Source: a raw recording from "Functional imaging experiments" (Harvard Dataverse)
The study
27 tethered flies express GCaMP6s and tdTomato in one mushroom body output neuron type (MBON03, MBON04 or MBON22). Each is recorded in five 5-minute trials: alone, before, during, and 1 h and 2 h after a second fly enters. Flies are apparently single- or group-housed (inferred from file labels).

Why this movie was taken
One recording of many, not chosen for its content. It is epoch 4 of 5 for an MBON22 (MBON-calyx) adult female, apparently single-housed, head-fixed on an air-supported ball, with the second fly still present; her alone trial is the control. Single-plane two-photon imaging of MBON22 neurites. Top, green: GCaMP6s (calcium). Middle: GCaMP6s dF/F, black (0 or less) to pale yellow (2 or more); F0 is each pixel's 20th percentile. Bottom, magenta: tdTomato, calcium-insensitive. 300 frames, 1.00 s apart, each the mean of 8 raw frames; 0.386 µm/pixel; orientation unknown. No timed stimulus; walking and encounters are not shown. Rigidly aligned on tdTomato and smoothed, with exposed edges filled by reflection; focal drift, deformation and bleaching are uncorrected, so changes shared with tdTomato may not be calcium. Contrast is set per movie. The authors excluded the first minute because laser onset may affect fluorescence. Frame 22 (21 s) is black: file damage.

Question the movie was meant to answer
What is MBON22 calcium activity like in this fly at this stage of social exposure, and does it differ from her other trials?

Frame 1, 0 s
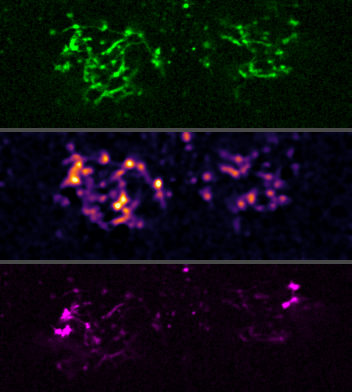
MBON22, the calyx mushroom body output neuron, collects signals where olfactory and other projection neurons meet Kenyon cell dendrites. In other work, one MBON22 per hemisphere has dendrites in the calyx, pedunculus and lateral horn, and sends terminals to the crepine on both sides of the brain [PMC4273437]. Calcium entering active MBON22 neurites brightens GCaMP6s, while tdTomato reports only how much labelled neurite lies in focus. The experiment asks whether this activity, in a fly free to walk with a companion still present, differs from her own trial alone.

Two separate fields of thin, branching, beaded neurites are in the plane, their centres only about 60 µm apart across the midline. They could be the bilateral terminals near the midline instead of calyx dendrites, in which case each field would probably mix branches of both neurons. As the recording opens, GCaMP6s is above its low-end baseline along much of both arbors, most strongly in scattered patches of the denser one, where dF/F approaches or reaches 2; the sparser arbor is more modestly raised. The strongest tdTomato clumps at the arbor edges show little dF/F, so the pattern does not simply follow the amount of label.

The neuron may therefore be starting in an elevated calcium state, but this falls within the minute affected by laser onset, and her other trials mostly open bright too. One frame cannot establish a social response.

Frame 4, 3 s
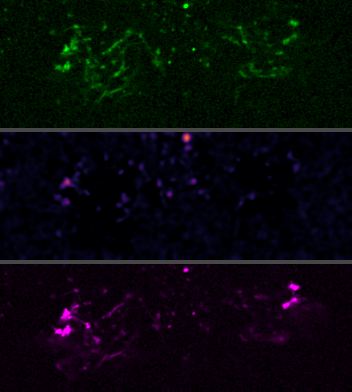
MBON22 is probably reacting to the laser switching on. GCaMP6s falls by almost 60% in both arbors within 3 s, and by the end much of the denser arbor sits at or below its 20th-percentile baseline, among its lowest levels in the trial. The tdTomato pattern barely changes and dims only about 13%, so most of this fall is not neurite leaving focus or shared bleaching.

The smooth decline would suit GCaMP6s releasing calcium as the neurites pump it out after firing slows, and the patches fade without any travelling front. However, the fall also opens this fly's alone trial and her other trials, though less deeply, so the companion is not needed to explain it. The laser could have evoked and then ended a brief response, or altered GCaMP6s itself. The two sides falling together adds little, because light reaches both at once and each MBON22 is known to send terminals to both sides.

From 1 s the tdTomato-rich clumps at both arbor edges brighten slightly in GCaMP6s while the mesh keeps falling and their tdTomato fades, so they do not report the same activity. A spot between the arbors also stays raised.

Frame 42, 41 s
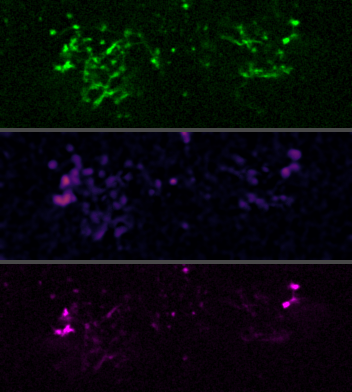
MBON22 comes back from its opening trough, then dips and recovers again more weakly. GCaMP6s reaches its lowest point at 9 s and climbs steeply between 10 and 12 s, just as a sudden displacement brings outer loops and beads into focus at 11 s. By 16 s the plane closely matches that at 3 s, yet GCaMP6s in both arbors is twice as bright while tdTomato is no brighter, so focus cannot explain the recovery.

A trough and recovery of similar timing open the alone, before and 2 h trials, and a shallower one the during trial. Laser onset is therefore the likeliest cause, and irreversible bleaching is ruled out as the main one.

The later decline to 35 s is mostly not calcium: both reporters lose about a quarter on the denser arbor as the brain shifts depth and tdTomato bleaches, with further displacements at 24 and 32–33 s. A calcium dip of perhaps 10% may lie beneath. From 35 to 41 s GCaMP6s rises about a quarter on both sides with tdTomato steady, which is probably real calcium entry. Walking or an encounter could trigger it, but neither is shown, and all this lies in the excluded minute.

The tdTomato-rich clumps brighten in GCaMP6s to 6 s while the arbors fall, so they again follow the neurites only loosely.

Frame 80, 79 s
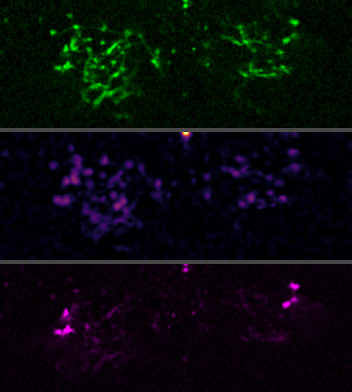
MBON22 holds its recovered calcium level to about 50 s, dips for some 8 s, and regains it by 60–62 s. Both arbors are high at 47 s, lie at about baseline from 52 to 57 s, and lose roughly 40% of their GCaMP6s between 47 and 54 s against 13–19% of their tdTomato. At matched depth calcium is down by about a fifth on both sides, so this is a real dip, not silence. It suits firing easing and GCaMP6s clearing, probably because shared Kenyon cell drive weakens or inhibition rises; the movie cannot tell which. No dip of this size appears at this time in the fly's other trials, but it falls within the excluded minute.

After 60 s the swings in GCaMP6s mostly follow depth. At 67–72 s the broad signal shrinks to isolated spots as the denser arbor's tdTomato clump changes shape. At 74 s a jolt brings a process leaving that clump and a second midline spot into focus with high dF/F, and by 76 s the familiar mesh returns. Body movement could push the brain this way, though none is shown. Once depth is allowed for, calcium stays roughly level from 60 to 79 s apart from a slight sag near 68 s.

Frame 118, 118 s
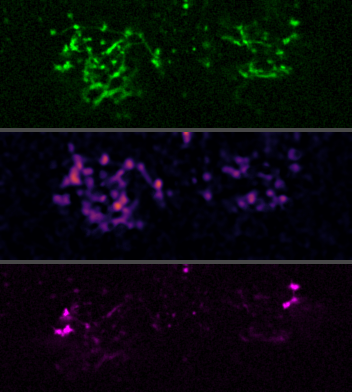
The fly's brain is rocking repeatedly through depth, so most of MBON22's apparent activity here is an exchange of neurites in the focal plane. dF/F jumps on both sides at 86, 95, 101–102, 110 and 114 s. Each time tdTomato gains the process leaving the denser arbor's clump and a stronger or doubled midline spot, and the beads below the denser arbor are lost. Between these jolts, at about 83–84, 90–92, 98–100 and 104–108 s, the same few spots stand out while the mesh sits near baseline. Neurites seldom in focus have a low F0, so such spots read high without firing. Jolts every 8–10 s would suit recurring movement such as walking, grooming or proboscis extension, none of which is shown.

A smaller calcium change probably rides on this. With the familiar mesh back at 112 s both arbors are weakly raised, and by 116–118 s GCaMP6s is 12–18% brighter while tdTomato gains only 5–7%. Measured against depth, calcium is slightly low at 112–114 s and slightly high from 115 s, a difference of under a tenth. Shared drive could produce it on both sides, but its trigger remains unseen.

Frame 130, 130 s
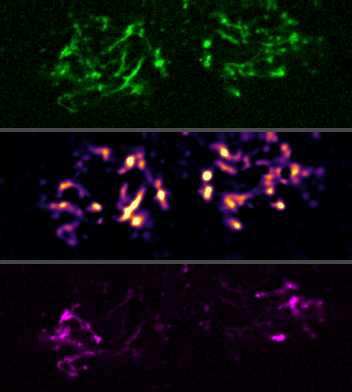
The fly's brain is probably shifting in depth, carrying different MBON22 neurites through the focal plane, so the strong signals at 124 and 130 s should not be read as calcium bursts. At both times tdTomato shows newly visible looping and beaded processes at the outer side of the denser arbor and a different set in the sparser one. The neurites with the highest dF/F, such as the thick oblique one in the denser arbor, also gain tdTomato. By 126 s the earlier arbor is back, and it stays until 128 s. A reversible, seconds-long displacement on both sides fits body movement, perhaps walking, grooming or proboscis extension, none of which is shown.

Calcium could still rise with such movement, but these frames cannot isolate it. The fall from 118 to 120 s also comes with a subtle depth change, so the rise credited to calcium at 118 s is less secure. At 122 s, however, a similar plane returns with weaker GCaMP6s, suggesting MBON22 calcium did decline modestly.

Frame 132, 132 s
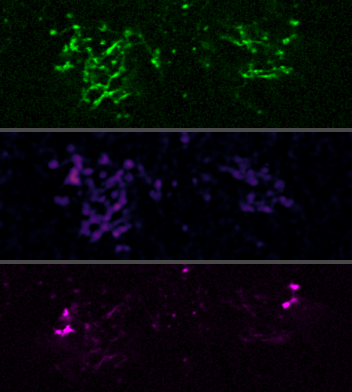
The fly's brain is probably settling back to its usual depth, returning the familiar MBON22 neurites to the focal plane. The outer loops and beaded processes fade in tdTomato at 131 s and are nearly gone by 132 s, leaving compact clumps and the faint fine mesh. The intermediate anatomy at 131 s suggests a continuous slide through depth, with both arbors changing together.

This supports the view that the strong dF/F at 130 s was largely displacement. The brightest patches disappear along with their neurites, while parts of the arbors that had read as baseline become weakly positive as the mesh returns. A large calcium burst would also have had to clear within 2 s, faster than most earlier declines here, though a smaller rise is not excluded.

With the mesh back, both arbors show a low, fairly even elevation, slightly stronger in the denser one. MBON22 therefore probably holds modest calcium, neither silent nor bursting, with no visible sign of a companion-evoked response.

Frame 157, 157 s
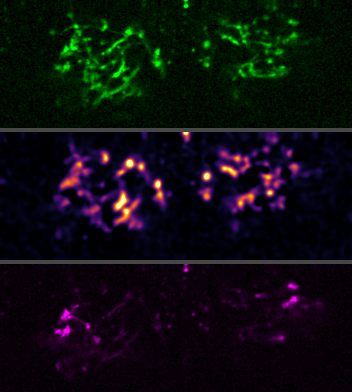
The fly's brain is probably rocking repeatedly through the focal plane, so most of the apparent MBON22 bursting here need not be calcium. At 136–137 and 157 s nearly the same beads and branches reach high dF/F, and both times tdTomato shows an extra process leaving the denser arbor's clump and a doubled midline spot. A smaller displacement comes at 153 s. At 149 s the plane lies the other way: that process is lost, and the beads below the denser arbor, absent at 136 and 157 s, are back. Raw GCaMP6s shows neurites being exchanged more than a uniform brightening. Bouts of movement or posture change could drive this, though neither is shown.

Some calcium entry is likely as well. From 132 to 140 s GCaMP6s brightens by about a fifth on both sides while tdTomato gains only 4–8%, and the broad elevation lasts to 148 s. Allowing for depth, both arbors run about 5% high from 137 to 147 s, and again by somewhat more at 157 s. That is small, bilateral and sustained, as weak shared drive would produce, but no social cause can be assigned.

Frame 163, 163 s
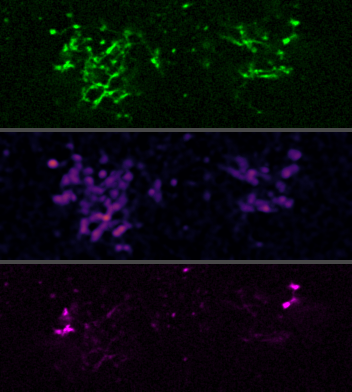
The fly's brain is probably sliding back out of the displaced position, and MBON22 is left with modest, widespread calcium instead of a burst. Between 157 and 158 s the brightest patches collapse while tdTomato loses the process leaving the denser arbor's clump and the second midline spot. So sharp a fall, tied to that anatomy, supports the earlier reading of displacement.

Smaller changes follow. GCaMP6s falls further on both sides by 159 s, stays low at 160 s, then partly recovers by 161–162 s while the main tdTomato pattern changes little. Weak shared drive could be loading calcium, but the midline spots brighten too, and they have tracked depth, so slight rocking may account for part of it.

By 163 s the plane has moved the other way, bringing a ring-like mesh and the beads below the denser arbor into focus. Both arbors remain fairly evenly raised, consistent with tonic, moderate activity. No companion-evoked response can be identified.

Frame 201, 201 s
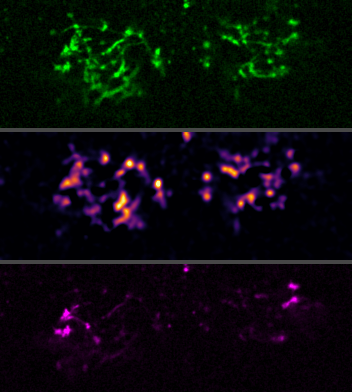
The fly's brain keeps moving between a recurring quiet depth and displaced ones, with little sign of MBON22 calcium changing underneath. At 165–169, 175, 183 and 194–195 s almost the same isolated spots stand out, including the beads below the denser arbor, while much of the still-visible mesh sits near baseline. Such a repeated pattern fits a position the brain returns to, with neurites seldom in focus reading high.

Between these states both arbors light up broadly. The largest rise, at 170–172 s, reaches nearly the mean dF/F of 201 s, and weaker ones follow at 176, 181, 186 and 190–192 s. Each comes as the beads below the denser arbor fade and tdTomato shifts, and after allowing for depth no calcium change beyond a few percent remains. Repeated movement by the fly would explain the recurrence better than a run of MBON22 bursts.

By 201 s both arbors reach high dF/F, but tdTomato again shows the process leaving the denser arbor's clump, and the beads below are lost, as at 157 s. Displacement probably explains most of this jump. If movement also recruits MBON22, these frames cannot separate the two, or reveal any effect of the companion.

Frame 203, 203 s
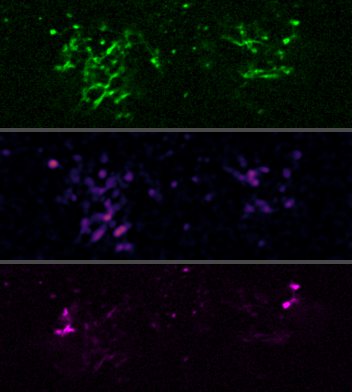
The fly's brain is probably sliding back from its displaced position within about 2 s, so MBON22's apparent burst at 201 s ends largely because different neurites enter the focal plane. At 202 s dF/F has dropped steeply on both sides, while in tdTomato the process leaving the denser arbor's clump is fading; by 203 s that process is gone and the beads below this arbor, faint at 202 s, are clear. An outer bead of the denser arbor gains GCaMP6s and a faint tdTomato spot as most neurites dim. A shared fall in calcium alone would not produce such opposite changes.

Some real calcium clearance may still contribute, because many branches recognisable at 201 and 202 s dim together. GCaMP6s could lose part of its signal in a second, but the anatomical shift prevents an estimate. Both arbors remain modestly and patchily raised at 203 s, consistent with weak tonic activity; no companion-evoked response can be identified.

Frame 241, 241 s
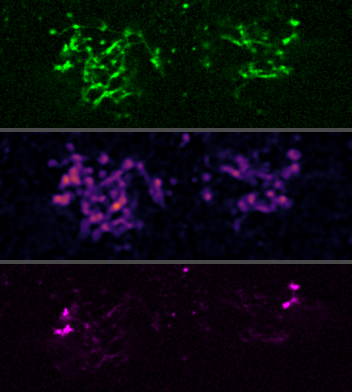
The fly's brain is still rocking through depth, and MBON22's apparent rises follow that movement. Both arbors brighten at 207 s, stay high from 212 to 219 s, and rise again at 226, 229 and 239–241 s; they shrink to nearly the same isolated spots at 222 and 235 s. The anatomy sorts these states. The beads below the denser arbor fade when the arbors are high, and its tdTomato clump weakens at 222 and 235 s, most at 222 s, when the spots are strongest. The 212–219 s elevation is the longest of these and could suggest a sustained calcium state, but the plane also stays at that depth throughout, and allowing for it leaves nothing clear.

The spot pattern is one position the brain often revisits. Its neurites can still have a low F0, because they are out of focus for much of the trial.

From 203 to 241 s the mesh gains about 30% in GCaMP6s but also 12–22% in tdTomato as it moves into better focus. The sparser arbor's clumps gain GCaMP6s with less change in tdTomato, but such clumps have followed the neurites only loosely, so they are weak evidence for shared drive. Nothing here identifies the companion as a cause.

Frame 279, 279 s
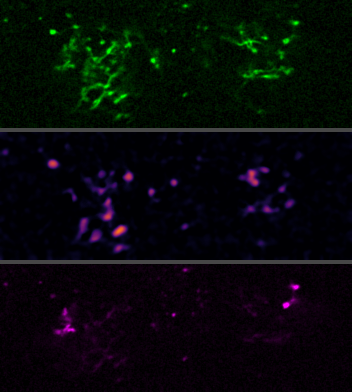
MBON22 shows no clear calcium change here, while the fly's brain settles at a shifted depth that repeated jolts interrupt. From 241 to 247 s dF/F drops on both sides, but not as a steady clearance: the isolated spots appear at 244 s and the mesh partly returns by 247 s. GCaMP6s and tdTomato both lose about a tenth of their brightness on the denser arbor, so lost focus explains the fall without any loss of calcium.

From 248 to 256 s the brain rests at the quiet depth: the denser arbor's tdTomato clump thins, its dominant midline spot dims, and the isolated spots stand out. Both arbors then flare at 258, 262, 268 and 276 s, each for about 2–3 s, and fall back to the same spots. At 262 s tdTomato shows the process leaving the denser arbor's clump and the sparser arbor's bright patch; at the other times the shift is smaller. Jolts every 4–8 s would suit repeated movement, though none is shown.

Allowing for depth, GCaMP6s varies by only a few percent throughout, so no MBON22 burst is evident. Calcium tied to the jolts themselves would be hidden, and no companion effect is identifiable.

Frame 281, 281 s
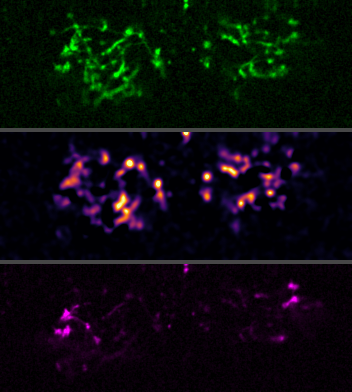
The fly's brain is probably jolted out of the quiet position it had returned to by 278–279 s, so MBON22's apparent burst at 281 s is largely an exchange of neurites in the focal plane. Within a second, tdTomato gains the process leaving the denser arbor's clump, a doubled midline spot and a bright patch in the sparser arbor. Meanwhile the beads below the denser arbor and the lower midline spot fade, and are essentially lost by 281 s. This is the displaced anatomy seen at 157, 201 and 262 s, arriving on both sides together, as a sudden movement might produce.

From 280 to 281 s dF/F climbs further across both arbors, although the new tdTomato process changes little. However, the arbors' tdTomato brightens along with their GCaMP6s, and traces of the old anatomy at 280 s suggest that its one-second average mixes both positions, which would make the signal appear to ramp. Any calcium contribution, or companion effect, remains unresolved.

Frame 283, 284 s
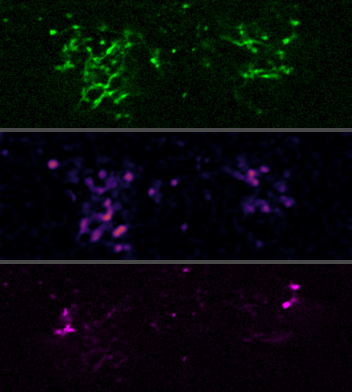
The fly's brain is probably slipping back to the position it left at about 280 s, so MBON22's apparent burst ends mainly because the displaced neurites leave the focal plane. At 283 s the anatomy is intermediate: in tdTomato the process leaving the denser arbor's clump has faded and the midline spot is still doubled but weaker, while the lower midline spot and the beads below the denser arbor are just appearing. By 284 s the doubled spot is single, the lower spot and beads are clear, and the outer bead of the denser arbor stands out again. The whole excursion lasts only about 4 s, which suits a brief movement.

The brightest branches lose more than half their dF/F by 283 s, but GCaMP6s summed over each arbor falls by only 4–7%, and tdTomato falls by more. The neurites are being exchanged, and calcium clearance is not needed to explain the change. The patchy dF/F left at 284 s comes from the spots that recur at this depth, so their low F0 accounts for it without weak activity; no companion effect is identifiable.

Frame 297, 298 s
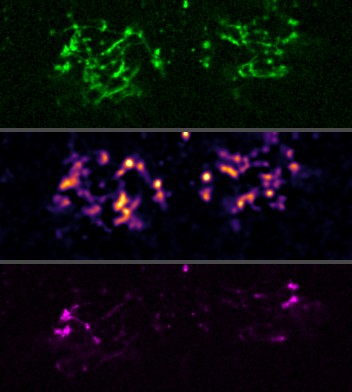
MBON22 probably stays quiet from 284 to 296 s, before the fly's brain is displaced again by 298 s, producing another apparent burst. During most of the quiet stretch the same isolated spots persist, including the outer bead and the beads below the denser arbor. They dip at 286 s and give way to a weakly raised mesh at 287–288 s as the brain drifts slightly in depth, then return from 289 s. The GCaMP6s change is small and partly shared with tdTomato, too little to establish calcium entry.

By 298 s those beads and the lower midline spot have gone from focus. In tdTomato the process leaving the denser arbor's clump, the doubled midline spot and the sparser arbor's bright patch return, as at 281 s, with faint outer processes like those at 130 s. Movement may also recruit MBON22, but this exchange of neurites hides any calcium rise. The companion's part in it cannot be judged without knowing when the fly moved.

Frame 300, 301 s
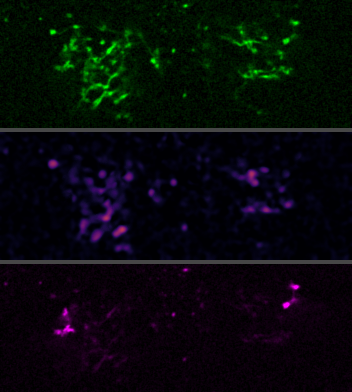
The fly's brain is probably slipping back from its displaced position, so MBON22's last apparent burst ends largely because other neurites enter the focal plane. Most of the shift takes a second: by 299 s tdTomato loses the process leaving the denser arbor's clump, the faint outer processes and the sparser arbor's bright patch, while the brightest dF/F patches collapse on both sides. A slower slide follows to 301 s, with the outer bead, the lower midline spot and the medial beads sharpening as many branches fade.

Calcium clearance is not needed here. From 299 to 301 s the neurites lose about 15% of their GCaMP6s and the same share of their tdTomato. The sparser arbor's clumps also dim in both reporters, and they follow the mesh too loosely to show activity.

Across the trial, the best-supported calcium changes are the opening trough and recovery, the dip at 52–58 s, and small bilateral rises at 115–119 and 137–147 s. Nearly every later burst tracks displacement, and calcium locked to those movements would be hidden.

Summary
In other work, one MBON22 per hemisphere has dendrites in the calyx, pedunculus and lateral horn and sends terminals to both sides of the brain [PMC4273437]. Firing loads calcium into its neurites and brightens GCaMP6s, while tdTomato reports which neurites are in focus. In this fly GCaMP6s falls about 60% in 3 s, bottoms at 9 s and recovers by 12–16 s, a laser-onset pattern also seen in her other trials. Calcium then rises by 41 s, dips by about a fifth at 52–58 s, and recovers by 60–62 s. Both arbors change together.

The brain is displaced repeatedly from 11 s to the end, commonly every 4–12 s, and this dominates the later signal. Apparent bursts, for example at 74, 86, 124, 130, 157, 171, 201, 262, 281 and 298 s, come and go with tdTomato anatomy. Once depth is allowed for, only small bilateral changes remain: slightly low at 112–114 s, higher at 115–119 s, lower again at 121–123 s, and about 5% high at 137–147 s. The fall at 241–247 s is shared with tdTomato. The isolated spots between jolts do not establish activity, because neurites often out of focus have a low F0.

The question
This movie answers the first part partly. Outside the excluded minute, MBON22 shows no clear large calcium event: anatomy in tdTomato accounts for about 80–90% of the GCaMP6s variation in the two arbors, leaving 3–4%. Her alone, before, during and 2 h trials leave a similar 3–4%, so no difference in fluctuating calcium between trials is detectable. A movement-independent change of 20% lasting 5 s would have been seen, but calcium locked to the displacements would be mostly hidden. Resting levels cannot be compared, because each movie has its own scaling, F0 and depth. The opening trough occurs in all five trials; the dip at 52–58 s is found only here at this size and time, but lies in the excluded minute. No encounter or walking is shown, so no social effect can be identified.

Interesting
1. Both arbors rise and fall together at 0–60 s. If each arbor mixes terminals of both MBON22s, two sides of the same cells would co-vary without any common input; shared Kenyon cell drive, arousal or laser onset are alternatives. Confidence is high for the co-fluctuation, low for its cause. Labelling one MBON22 alone, with volumetric imaging and a delayed start after laser onset, could test it.

2. The brain repeatedly visits similar displaced positions, sometimes returning within seconds. Recurring behaviours such as walking bouts or proboscis extension could push it, and might also recruit MBON22. Confidence is high for displacement, low for the behaviour. Body video, ball tracking and fast volumetric imaging would separate movement from calcium.

3. The tdTomato-rich clumps at the arbor edges brighten in GCaMP6s at 1–6 s while the fine mesh dims, and follow it only loosely later. They could be a compartment with different calcium entry, have a different reporter ratio, or belong to another labelled cell or tissue. Confidence is moderate for the mismatch, low for the cause. Single-cell labelling with volumetric imaging during odour or direct stimulation could distinguish these.

